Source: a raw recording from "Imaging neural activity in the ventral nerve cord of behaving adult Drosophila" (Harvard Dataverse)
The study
The authors open the dorsal thorax of adult female flies, removing flight muscle and part of the gut, so that nerve-cord neurons can be imaged by two-photon microscopy while the tethered fly moves its legs on an air-supported ball.

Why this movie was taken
It is one whole trial from a collection made to assess the functional properties of Moonwalker Descending Neurons (MDN split-Gal4, VT44845-DBD; VT50660-AD), chosen because earlier artificial-activation experiments implicated them in walking. Left: x-z cross-section of the neck connective, 0.145 µm/px horizontally, depth vertical (scale unknown). Cyan is GCaMP6s (calcium), red is tdTomato (activity-independent), white is both. Spots are not individually identified and may include other axons; the fly's left and right are unrecorded. Frames average two scans, smoothed, without motion correction, so tissue movement remains. Right: simultaneous infrared side view, one snapshot per frame; yellow is a computed tint for pixels that moved, and black means no video (before 0.8 s). Steps and walking direction are not resolved. 300 frames, 0.821 s apart, 0-245.4 s. No air puff registered; no control group.

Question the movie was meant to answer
Does the calcium signal in these axons change over the trial, and is any change related to the fly's behaviour?

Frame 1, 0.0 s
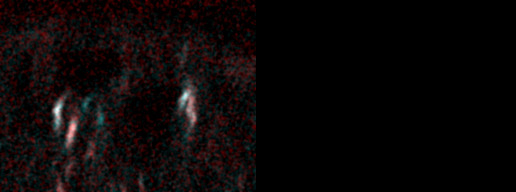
The axons cut across here run through the neck connective, the cable that carries the brain's commands to the leg circuits of the ventral nerve cord. Moonwalker neurons are known from other work as four brain cells, two left and two right, whose descending axons reach the leg neuropils, and forcing them to fire makes a fly walk backward [PMC7710706; PMC13001486]. This trial asks the reverse: whether they become active when the fly behaves on its own. Spikes open voltage-gated calcium channels, and calcium entering the axon brightens GCaMP6s, which fades over a second or more, so bursts register better than single spikes. tdTomato ignores calcium, so a rise in GCaMP6s alone suggests activity, while a shared change suggests tissue movement.

At the start, labelled axons lie in two groups, probably on opposite sides of the connective, their profiles stretched by depth blur. Each group shows two profiles, one balanced or GCaMP6s-rich and one tdTomato-rich, and beside one group lies a dim, GCaMP6s-rich pair. That group and the dim pair are both split by about 2 µm in the same direction, so probably the connective jumped between the two averaged scans and each axon appears twice. If so, the matching difference between copies on both sides could mean calcium was already changing between scans. One frame cannot settle that, and the fly's behaviour is still unknown, as its video has not begun.

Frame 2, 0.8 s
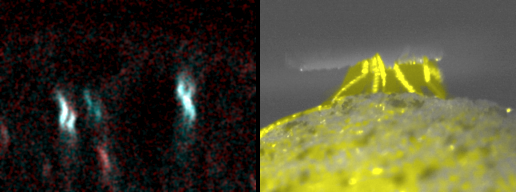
The axons on both sides of the connective probably gain calcium while the fly is moving, as expected if these descending neurons are firing more. GCaMP6s relative to tdTomato rises by about half on both sides within one frame, and every copy of the main profiles now carries strong GCaMP6s. Movement alone should change both markers together, so a rise relative to tdTomato favours calcium entry. The main profiles and the dim pair have bent and drawn closer together, so the connective is still moving, but overlap of copies would not by itself change their pooled marker balance. The dim GCaMP6s-rich pair brightens somewhat in both markers, so it gives no comparable sign of calcium entry.

The fly's video begins here, with movement flagged along the legs and across the ball, suggesting active leg movement. Because the earlier behaviour is unseen, I cannot tell whether calcium rose before, with or after movement onset, nor whether the fly is walking backward.

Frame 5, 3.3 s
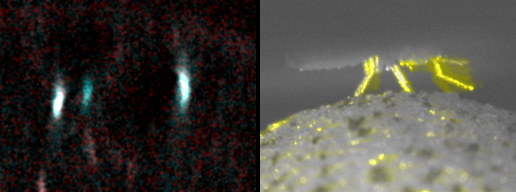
The main axons' calcium climbs a little further and then starts to ease as the fly goes from vigorous leg movement to near-quiet footing. GCaMP6s relative to tdTomato peaks on both sides at 1.6 s, while legs and ball are strongly flagged, and is roughly a fifth lower by 3.3 s, though still high. By then the ball is almost still. Two legs rest on it with little flagged motion, while another, at one end of the body, swings out clear of the surface. A bout that was pushing the ball has probably ended, with that leg still adjusting.

The connective settles too: axon profiles that were kinked or forked at 1.6 s are straight by 2.5 s and each main group forms a single profile, so those shapes probably came from tissue shifting during the scan.

GCaMP6s stays strong after the ball slows, which is compatible with the indicator's slow decay, so it does not show continued firing.

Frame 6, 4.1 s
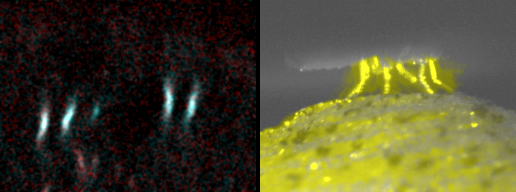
The fly drives the ball again: within one frame of near-stillness, its legs and much of the ball surface are flagged as moving, so the quiet at 3.3 s was at most a brief pause, not a settled rest. The side view still does not show the walking direction.

The neck connective is probably displaced by this renewed effort. Each main group changes from one profile to two, with nearly the same sideways gap of a little over 3 µm on both sides, and the dim GCaMP6s-rich profile fades as it too is split. Each frame averages two scans, so a connective that jumped between them would show every axon twice at reduced brightness; that explains the shared gap better than neighbouring axons coming apart.

GCaMP6s remains strong in all four main profiles, at most slightly higher relative to tdTomato than a frame earlier. A new burst of firing is therefore not shown, though a response could lag or be masked by the displacement.

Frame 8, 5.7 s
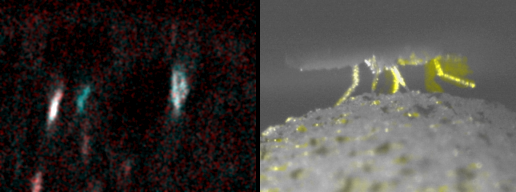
The main axons' calcium is probably falling as the fly's push on the ball fades. GCaMP6s relative to tdTomato drops by about a quarter between 4.1 and 5.7 s on both sides together, while total tdTomato changes little. The ball slows by 4.9 s and has nearly stopped by 5.7 s. One leg at the end of the body that lifted at 3.3 s again extends clear of the surface, while others keep their footing. The fly is therefore moving in short, interrupted bouts, though the direction remains unresolved.

As the effort wanes, both doubled main groups return to one profile each and a single dim GCaMP6s-rich profile remains, as expected if a displaced connective had been caught at two positions.

The group opposite the dim axon has become broad, mottled and dimmer in both markers, which suggests residual motion, but its marker balance falls in step with the other side. Two frames cannot separate a true end of firing from a brief dip, yet a decline shared by both sides fits calcium draining after a bout.

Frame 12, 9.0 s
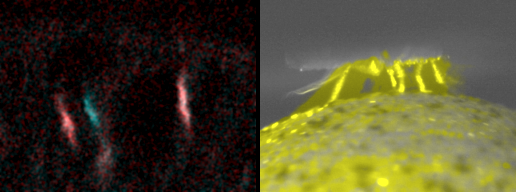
The main axons on both sides of the connective are probably losing calcium because the firing that raised it has stopped. From 6.6 s, when the ball is still and only one leg keeps swinging, through the near-complete quiet at 7.4 s, GCaMP6s keeps falling relative to tdTomato in both groups, and by 8.2 s tdTomato dominates. By 9.0 s the ratio is about a third of its 4.1 s level. The whole fall fits one smooth decay with a time constant near 3 s, a plausible pace for GCaMP6s draining after firing ends around the time the fly slowed. The profiles stay single and nearly straight through most of it, and the neighbouring GCaMP6s-rich axon keeps its balance, which argues against a plane shift or a general loss of GCaMP6s detection.

The fly begins moving again at 8.2 s and drives the ball vigorously by 9.0 s, tilting the axon profiles, yet GCaMP6s is still falling. Leg movement therefore does not by itself bring an immediate calcium rise in these axons; a delayed response, or activity tied to only some kinds of bout, remains possible.

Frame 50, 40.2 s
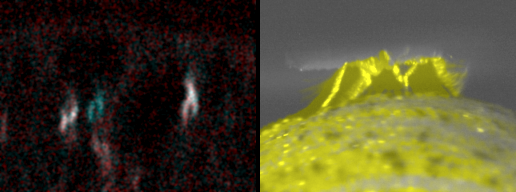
The main axons on both sides of the connective probably fire in a series of shared bursts rather than one slow wave. GCaMP6s relative to tdTomato climbs from its low near 9 s to peaks at 14.8 s, 19.7 s and, more weakly, 25.4 s, falls to a deep trough near 31 s, and climbs again to about balance at 39.4 s, just before this moment. The rise before the 19.7 s peak is abrupt, most of it within one frame. The two sides change together, as a shared drive from the brain would produce. The neighbouring GCaMP6s-rich axon and a deeper tdTomato-rich profile do not show these swings, so a shift of plane or detection is unlikely to explain them. At 19.7 s all of these profiles double, supporting displacement between averaged scans rather than extra axons.

The fly drives the ball through nearly all of this, with calcium high or low, so movement alone does not set activity. It halts for about one frame at 23.0 s, legs standing on a still ball, and calcium there is intermediate, little different from the frames around it. The ball does slow before the last rise, at 37.8 s, but the jump at 18.9 s comes during strong driving. The kind of movement, perhaps walking direction, might matter, but the side view cannot resolve it.

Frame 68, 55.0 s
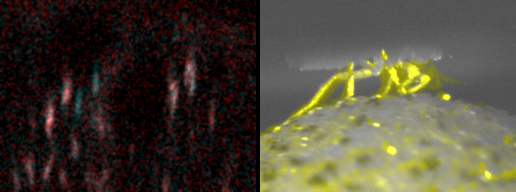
The main axons on both sides of the connective probably fire in another brief, shared burst, then stay mostly low as the fly changes how it uses its legs. Calcium ebbs after 40.2 s: tdTomato dominates both groups by 42.7 s, with the low point near 44.3 s. The ball slows at 45.1 s with the legs drawn in, GCaMP6s starts to climb, and it peaks at 46.8 s at about twice its low, more strongly in the group farther from the neighbouring axon. It is still raised at 47.6 s and gone by 50.1 s. The neighbouring GCaMP6s-rich axon does not follow, which favours a burst of firing over a general detection change.

This calcium signal does not follow vigour. The fly drives the ball strongly at the 46.8 s peak and just as strongly at 50.1 s with GCaMP6s low.

From 54.2 s the ball is quieter while some legs are sharply folded and moving, perhaps grooming or repositioning, and a small shared GCaMP6s gain appears at 54.2 s but not at 55.0 s. At 55.0 s the main and neighbouring axons all double with a similar offset, and extra deep profiles appear, so the connective has moved. The slight difference between sides is therefore weak evidence.

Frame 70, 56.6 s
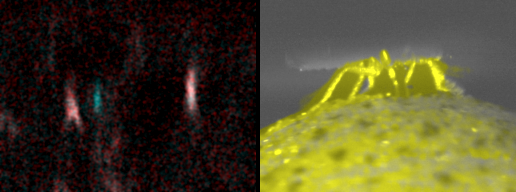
The fly ends its folded-leg episode and returns to pushing the ball, without an accompanying calcium rise in the main axons. By 55.8 s the folded legs have straightened and reach toward the ball, which moves only modestly; by 56.6 s the legs are spread and nearly the whole near surface of the ball is flagged. The sequence fits a switch from grooming or repositioning to vigorous leg drive, direction unresolved.

The connective settles between these efforts: the doubled main and neighbouring axons each become single at 55.8 s and the extra deep profiles vanish, as expected if displacement had produced them. One main group then forks at its lower end as the drive begins, probably from renewed tissue shift.

GCaMP6s stays steady and clearly behind tdTomato on both sides, and the slight difference between sides persists unchanged. This again separates calcium from vigour, although a response to a bout this new could still lag.

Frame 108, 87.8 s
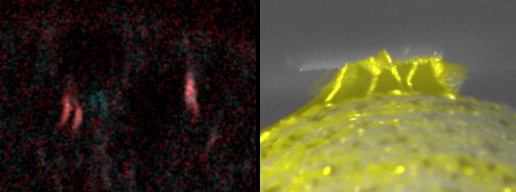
The main axons on both sides of the connective probably fire in a strong, shared burst and then fall quiet, giving one of the clearest calcium rises so far. tdTomato dominates both groups at 61.6 s; GCaMP6s starts up at 64.8 s, when the ball slows, overtakes tdTomato by 65.7 s and peaks at 67.3 s at more than five times its low, staying high for about six seconds until 71.4 s. Each group is doubled at the peak, which should dilute its signal, yet GCaMP6s brightens markedly. The neighbouring axon stays dim and GCaMP6s-rich, so calcium entry explains this better than displacement. By 77.1 s tdTomato dominates again. A weak shared gain at 79.6 s, just after the ball slows at 78.0 s, interrupts this quiet, and by 87.8 s calcium is low.

During the rise the fly holds several legs bunched and steep while one at the end of the body stretches out, and the ball is only modestly flagged with crisp texture, as though turning slowly. When calcium is low later, the legs are spread and streaked ball marks suggest faster rotation. This hints that the axons fire during slower or differently organised stepping, perhaps a reversal. But the ball is also fairly crisp at 61.6 s with calcium low, so slowness alone is not sufficient, and direction remains unresolved.

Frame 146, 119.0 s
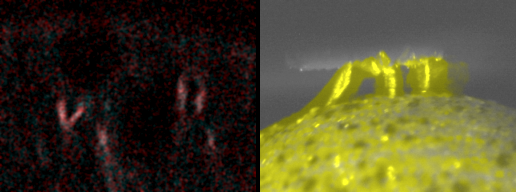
The main axons on both sides of the connective probably produce another shared calcium rise, then lose it over several seconds. tdTomato dominates both groups through 92.7 s, and a small gain at 96.8-98.5 s does not last. GCaMP6s begins to climb at 102.6 s and peaks at 104.2 s at about three times its previous level, more obviously in the group farther from the neighbouring GCaMP6s-rich axon. It then falls steadily until tdTomato dominates strongly at 110.8-112.4 s. The neighbouring axon stays dim at the peak, favouring activity over a detection change. A weak shared recovery at 113-117 s follows before calcium is low again at 119.0 s.

The strong rise starts in the frame when the ball slows and the legs stand steep, at 102.6 s. A frame later one leg is sharply bent and the ball's texture is smeared obliquely, suggesting fast, perhaps turning, rotation. So slowing may open the event, but firing is not confined to slow stepping; an altered movement pattern, including turning or reversal, remains possible. By 119.0 s the fly still drives the ball with calcium low, while forked and doubled axons indicate renewed connective displacement.

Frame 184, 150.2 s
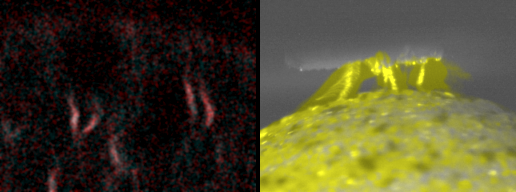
The main axons on both sides of the connective probably go from a quiet spell into one long, stepped calcium rise. A weak gain at 123.9 s fades, and GCaMP6s reaches one of its lowest levels at 134.6 s. It then climbs to near balance at 139.5 s, holds a first plateau at 141-142 s, dips, and dominates both groups at 144.4-145.3 s, more than four times the low. It drains over the next five seconds and is low again at 150.2 s, so strong firing probably stopped soon after the peak. The deeper profile stays tdTomato-rich at 145.3 s, and the neighbouring axon stays dim, which argues against a detection change. The doubling at 150.2 s dilutes both markers but should not by itself reverse their balance.

The fly slows sharply twice, at 121.5 and 131.3 s, the ball nearly still both times. The first is followed only by the weak gain, the second by none, so slowing alone does not recruit these axons. When calcium is higher, several legs stand separate and sharply outlined, some steep or bent, and the ball slows again at 141.2 s; when it is low, the legs mostly spread and reach. Single snapshots cannot show whether that pattern is reversal, turning or a step phase.

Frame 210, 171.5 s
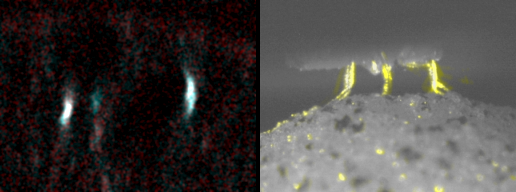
The main axons on both sides of the connective probably stay quiet through most of a long stretch of walking, then fire in two steps as the fly slows to a stop. tdTomato leads in both groups from 150.2 s through 164.1 s while the fly drives the ball; a weak shared gain at 158-160 s follows a moment of bunched legs with one swung clear of the surface at 157.6 s. GCaMP6s then climbs to balance at 167.4 s, while some legs are sharply folded, slips back by 169.1 s, and rises again from 170.7 s to dominate both groups at 171.5 s. Stillness would sharpen both markers without favouring GCaMP6s, and the neighbouring axon stays dim, so calcium entry is the better explanation.

The ball is already slowing at 170.7 s and almost motionless at 171.5 s, with the standing legs showing only slight movement. The rise therefore begins with or before the slowing, and may accompany stopping or a brief reversal just before it. Indicator decay means firing need not continue during the pause. The altered-leg-pattern idea from 150.2 s should be widened to include slowing or halting, although GCaMP6s fell during the quiet at 7.4 s, so stillness alone does not sustain activity.

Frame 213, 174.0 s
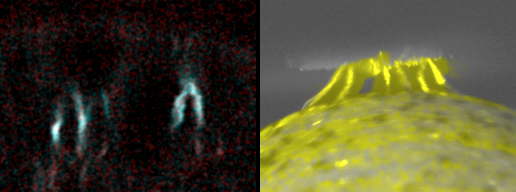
The main axons on both sides of the connective probably gain still more calcium as the fly leaves its pause and resumes driving the ball. The legs and part of the ball move again by 172.4 s, and by 174.0 s the legs are spread and the ball surface is streaked. GCaMP6s relative to tdTomato rises by about a third between 171.5 and 172.4 s on both sides, and is as high at 173.2 s, when each group is nearly single again, while the deeper profile stays tdTomato-rich. A further rise cannot come from indicator decay, so firing continued or strengthened around the restart.

By 174.0 s both markers are dimmer as each group doubles, but their balance has hardly changed, so this is dilution by displacement rather than a calcium loss. The neighbouring axon forks with the main group at 172.4 s, so displacement explains the split better than separating axons.

The rise noted at 171.5 s therefore spans slowing, pause and restart, perhaps a transition between movement patterns rather than stopping alone; direction remains unresolved.

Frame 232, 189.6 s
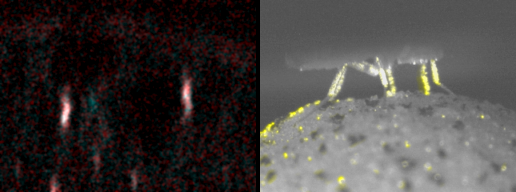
The main axons on both sides of the connective probably fire again, several seconds after the fly restarts, then fall quiet together. GCaMP6s slips to nearer balance at 174.8-175.6 s, then climbs to a second peak at 177.3 s as high as the first, and is still strong at 178.9 s. Indicator decay cannot produce a second climb, so this is renewed firing. By 182.2 s tdTomato dominates both groups. One brief shared gain, to about balance, breaks the quiet at 185.5 s, just after the ball slows at 184.7 s; the neighbouring axon, where visible, stays GCaMP6s-rich.

The legs are steep and bunched and the ball slower at 176.5-177.3 s, as calcium climbs, and spread and reaching from 178.1 s, so calcium falls after the leg pattern changes. Indicator lag could explain that order, though single snapshots cannot prove a switch in stepping.

At 189.6 s the ball is nearly still with only slight leg movement, yet GCaMP6s stays behind tdTomato. Unlike the 171.5 s pause, this one has no accompanying rise so far, which weakens halting alone as the trigger.

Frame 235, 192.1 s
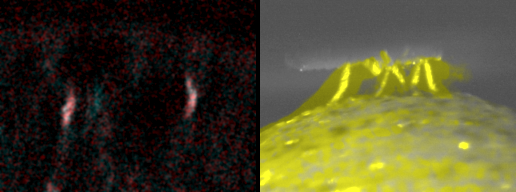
The fly goes abruptly from its brief stand into vigorous leg drive, while the main axons on both sides of the connective stay quiet. By 190.4 s the legs and most of the near ball surface are moving, and the legs take a different arrangement at each following moment, with the ball's marks streaked, as expected from sustained stepping in an unresolved direction.

GCaMP6s does not rise in either group: it is at most near balance with tdTomato at 190.4 s and again behind it by 192.1 s. The neighbouring axon remains GCaMP6s-rich, so the indicator is still detected. One group forks at 190.4 s and both double at 191.2 s before becoming nearly single, which fits the connective being jolted as the legs push off.

Neither this halt nor this restart brought a clear calcium rise, so the transition idea from 174.0 s cannot apply to every stop and start. Nearly two seconds of driving makes indicator lag a weaker excuse, though weak firing could escape detection.

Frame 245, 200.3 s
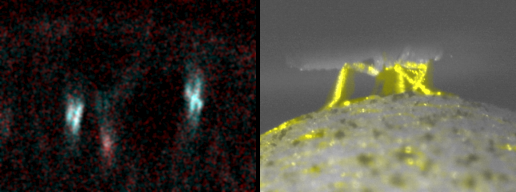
The main axons on both sides of the connective probably fire in a strong shared burst as the fly changes how it drives the ball. tdTomato dominates both groups through 197.0 s, at some of the lowest calcium of the trial, and only a slight gain shows at 197.8 s. By 198.6 s, one frame later, GCaMP6s has surged on both sides; it peaks at 199.4 s, about five times its low, and is already slightly lower at 200.3 s. The deeper profile stays tdTomato-rich and the neighbouring axon stays dim, which favours calcium entry. The groups became nearly single as the surge began, which could add brightness but not reverse the marker balance.

The legs reach and spread while calcium is low through 196.2 s. At 197.8 s they are more bunched, one leg at the end of the body is lifted clear, and the ball is slower, in the frame when GCaMP6s first stirs; at 198.6 s the ball is more strongly flagged, and by 200.3 s it has slowed with the legs steep and crossed. This sequence revives the altered-leg-pattern idea without needing a full halt. Indicator delay means firing could have started with or before the leg change, and reversal remains unproven.

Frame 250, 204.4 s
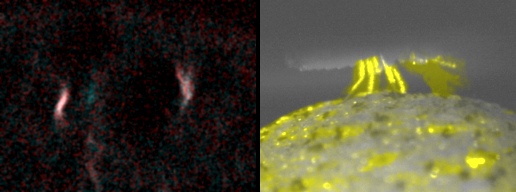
The burst in the main axons is already fading at 200.3 s, about a second after its peak, and calcium then drains from both sides together. GCaMP6s has slipped toward balance by 201.1 s, is near it at 201.9 s, and is behind tdTomato from 202.7 s through 204.4 s, by which time the ratio is less than half its peak but still about twice its level before the burst. The fall has a time constant near 3 s, about what slow GCaMP6s decay would give if most firing stopped by 200-201 s. The neighbouring axon stays GCaMP6s-rich, and the main groups fork at different moments, so tissue displacement does not explain the shared fall.

As calcium falls, the fly returns to vigorous drive: one leg reaches far along the ball at 201.1 s and most of the near surface is moving by 202.7 s. That matches the earlier switch to spread, reaching legs. However, the ball has slowed by 203.5 s and several legs are bunched and steep at 204.4 s, with GCaMP6s still falling. A bunched posture in one snapshot is therefore not enough to predict firing, although a response to it could still lag.

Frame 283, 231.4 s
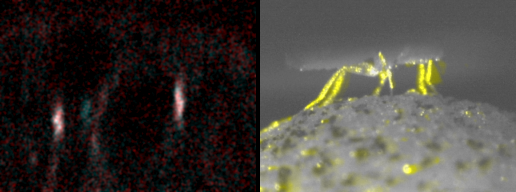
The main axons on both sides of the connective probably stay mostly quiet through another stretch of vigorous walking, apart from one weak burst, then regain some calcium as the fly stops. After the bunched posture of 204.4 s calcium shows only a slight, passing gain and keeps draining until tdTomato dominates at 208.5 s. At 210.1 s the ball nearly stops, with legs bunched and one at the end of the body lifted clear, and by 210.9 s GCaMP6s relative to tdTomato has about doubled on both sides, still short of balance in the group near the neighbouring axon. It is largely gone by 213.4 s. tdTomato then dominates through 229 s, while the legs are spread and reaching and most of the ball surface is moving.

By 231.4 s the ball is almost still, a few legs move slightly, and GCaMP6s has partly recovered in both single profiles, the gain starting only as the fly slows. The neighbouring axon is clearer too, so steadier tissue may sharpen everything, but that should not by itself shift the marker balance. This resembles the 171.5 s pause, though much weaker, and matches the modest level of the 189.6 s one. Slowing therefore accompanies firing only sometimes, and strongly in few cases.

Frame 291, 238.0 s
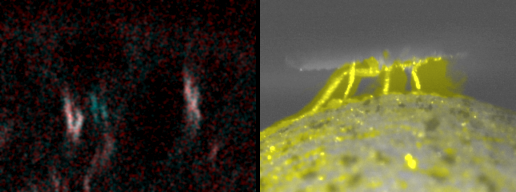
The main axons on both sides of the connective probably hold modest calcium while the fly stands, with no strong burst until at most a slight gain around the restart. From 232.3 s through 235.6 s the legs keep one posture and the ball is motionless, while GCaMP6s stays somewhat behind tdTomato, nearly level in the group opposite the neighbouring axon and creeping up in the group beside it. A burst fading from before the stop should have drained over these seconds, so this level is better read as rest or weak ongoing firing.

The neighbouring GCaMP6s-rich axon behaves differently: its GCaMP6s grows by about half during the stand while its faint tdTomato changes little. Its profile is single and the tissue still, so this probably reports its own slow calcium rise during rest.

By 237.2 s the fly is driving the ball again, and GCaMP6s edges up to balance in the group beside the neighbouring axon but less clearly opposite. By 238.0 s the legs have moved to a new arrangement and both groups are tdTomato-rich. So brief and uneven a gain is weak evidence of firing. Matching doubling of the neighbouring axon again indicates connective displacement.

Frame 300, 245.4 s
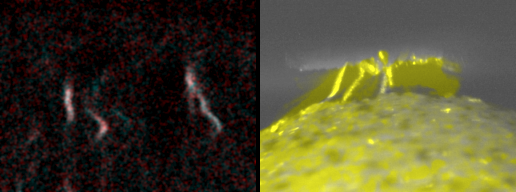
The main axons on both sides of the connective probably fall quiet as the fly resumes walking, then regain some calcium as the recording ends. tdTomato leads in both groups from 239.7 to 242.9 s, lowest at 242.1 s, while the fly drives the ball through changing, mostly spread leg arrangements, so the slight gain at 237.2 s did not grow into a burst.

GCaMP6s recovers on both sides from 242.9 s. At 243.8 s both groups are single and undistorted and already much nearer balance, and they reach about twice the 242.1 s level at 244.6-245.4 s, when the legs are more bunched. The connective is then strongly jolted: profiles tilt, bend and double, and the marker balance differs between copies of one group. The clean frame at 243.8 s makes a modest, shared rise likely all the same, though the recording ends before it can be followed.

Across the trial, shared calcium rises recur but follow neither movement nor vigour alone. They tend to begin around a momentary slowing of the ball, yet most slowings bring no strong rise; whether they mark backward walking remains unresolved.

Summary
Moonwalker axons carry brain commands through the neck connective to leg circuits. When they fire, calcium enters and GCaMP6s brightens relative to tdTomato, then fades over seconds. The main axon groups on both sides, probably Moonwalker axons, alternated between quiet and shared calcium rises. Early calcium was high, peaking at 1.6 s, and fell from 4.1 to 9.0 s, continuing to fall as vigorous walking resumed. Strong rises peaked at 19.7, 67.3, 104.2, 144-145, 172.4, 177.3 and 199.4 s, with intermediate ones at 14.8, 25.4, 39.4, 46.8, 141-142, 167.4 and 185.5 s and weaker ones near 79.6, 124, 159 and 210.9 s. Between them, tdTomato dominated, for example at 82-95, 150-157, 193-197 and 215-229 s, mostly while the fly drove the ball with spread, reaching legs. The modest level during the stand at 232-236 s probably reflects rest or weak firing, and a modest gain begins at 243.8 s. Leg effort repeatedly displaced the connective, bending or doubling axon profiles, so I trust shared changes in marker balance more than shape or brightness.

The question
Partly answered. Calcium changes over the trial: GCaMP6s rises and falls up to about fivefold relative to tdTomato on both sides, most convincingly at 62-77, 170-182 and 197-204 s, while the neighbouring axon and deeper profile do not follow. The relation to behaviour is real but loose. Walking alone does not raise calcium (9.0, 119.0, 192.1 s). Rises tend to begin within about a frame of a momentary slowing of the ball, more than chance alignment would give (64.8, 102.6, 171.5, 197.8 s), often with bunched or steep legs. But only about a third of slowings are followed by a clear rise: those at 131.3 and 189.6 s bring none, and the jump at 18.9 s comes during strong driving. In another fly of this collection, calcium also rose strongly as it stopped and stayed up through much of a 30 s stand, yet another of its stands brought little. Other work reports sustained Moonwalker calcium during backward walking [PMC7710706]. A slow-down followed by a reversal would fit, but unresolved direction and indicator lag leave that untested here, and these recordings cannot show cause.

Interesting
First, both sides rise and fall together in every strong event, and frame by frame throughout (correlation 0.97). Shared brain input could do this, or electrical coupling: a preprint reports gap junctions between Moonwalker cells that let them fire synchronously [PMC13001486]. I am confident of the synchrony at this sampling, but not of its cause. Faster imaging of identified axons, with that coupling removed, would test it.

Second, burst length varies. Decays after bursts are alike, with time constants of 2.4-3.3 s, but high calcium spans about ten seconds at 171-181 s with two separate peaks, whereas the 199.4 s burst is single and falls below balance by 202.7 s. Firing duration might set how long a movement change lasts. My confidence is moderate to high for the difference and low for its meaning. Electrical recording with ball-rotation tracking, then activation for different durations, would test this.

Third, an axon beside one main group is dim and GCaMP6s-rich and ignores the bursts, but it is not silent: its signal fades by about half over the first 90 s, in both markers and so probably by bleaching or drift, and its GCaMP6s grows by about half during the 232-236 s stand. A similar GCaMP6s-rich axon lies between the main groups in two other flies and also ignores their rises. It is probably another cell type with unequal marker expression, perhaps active at rest. I am confident it behaves differently, but not of its identity. Tracing single labelled cells and imaging it across many stands would help.

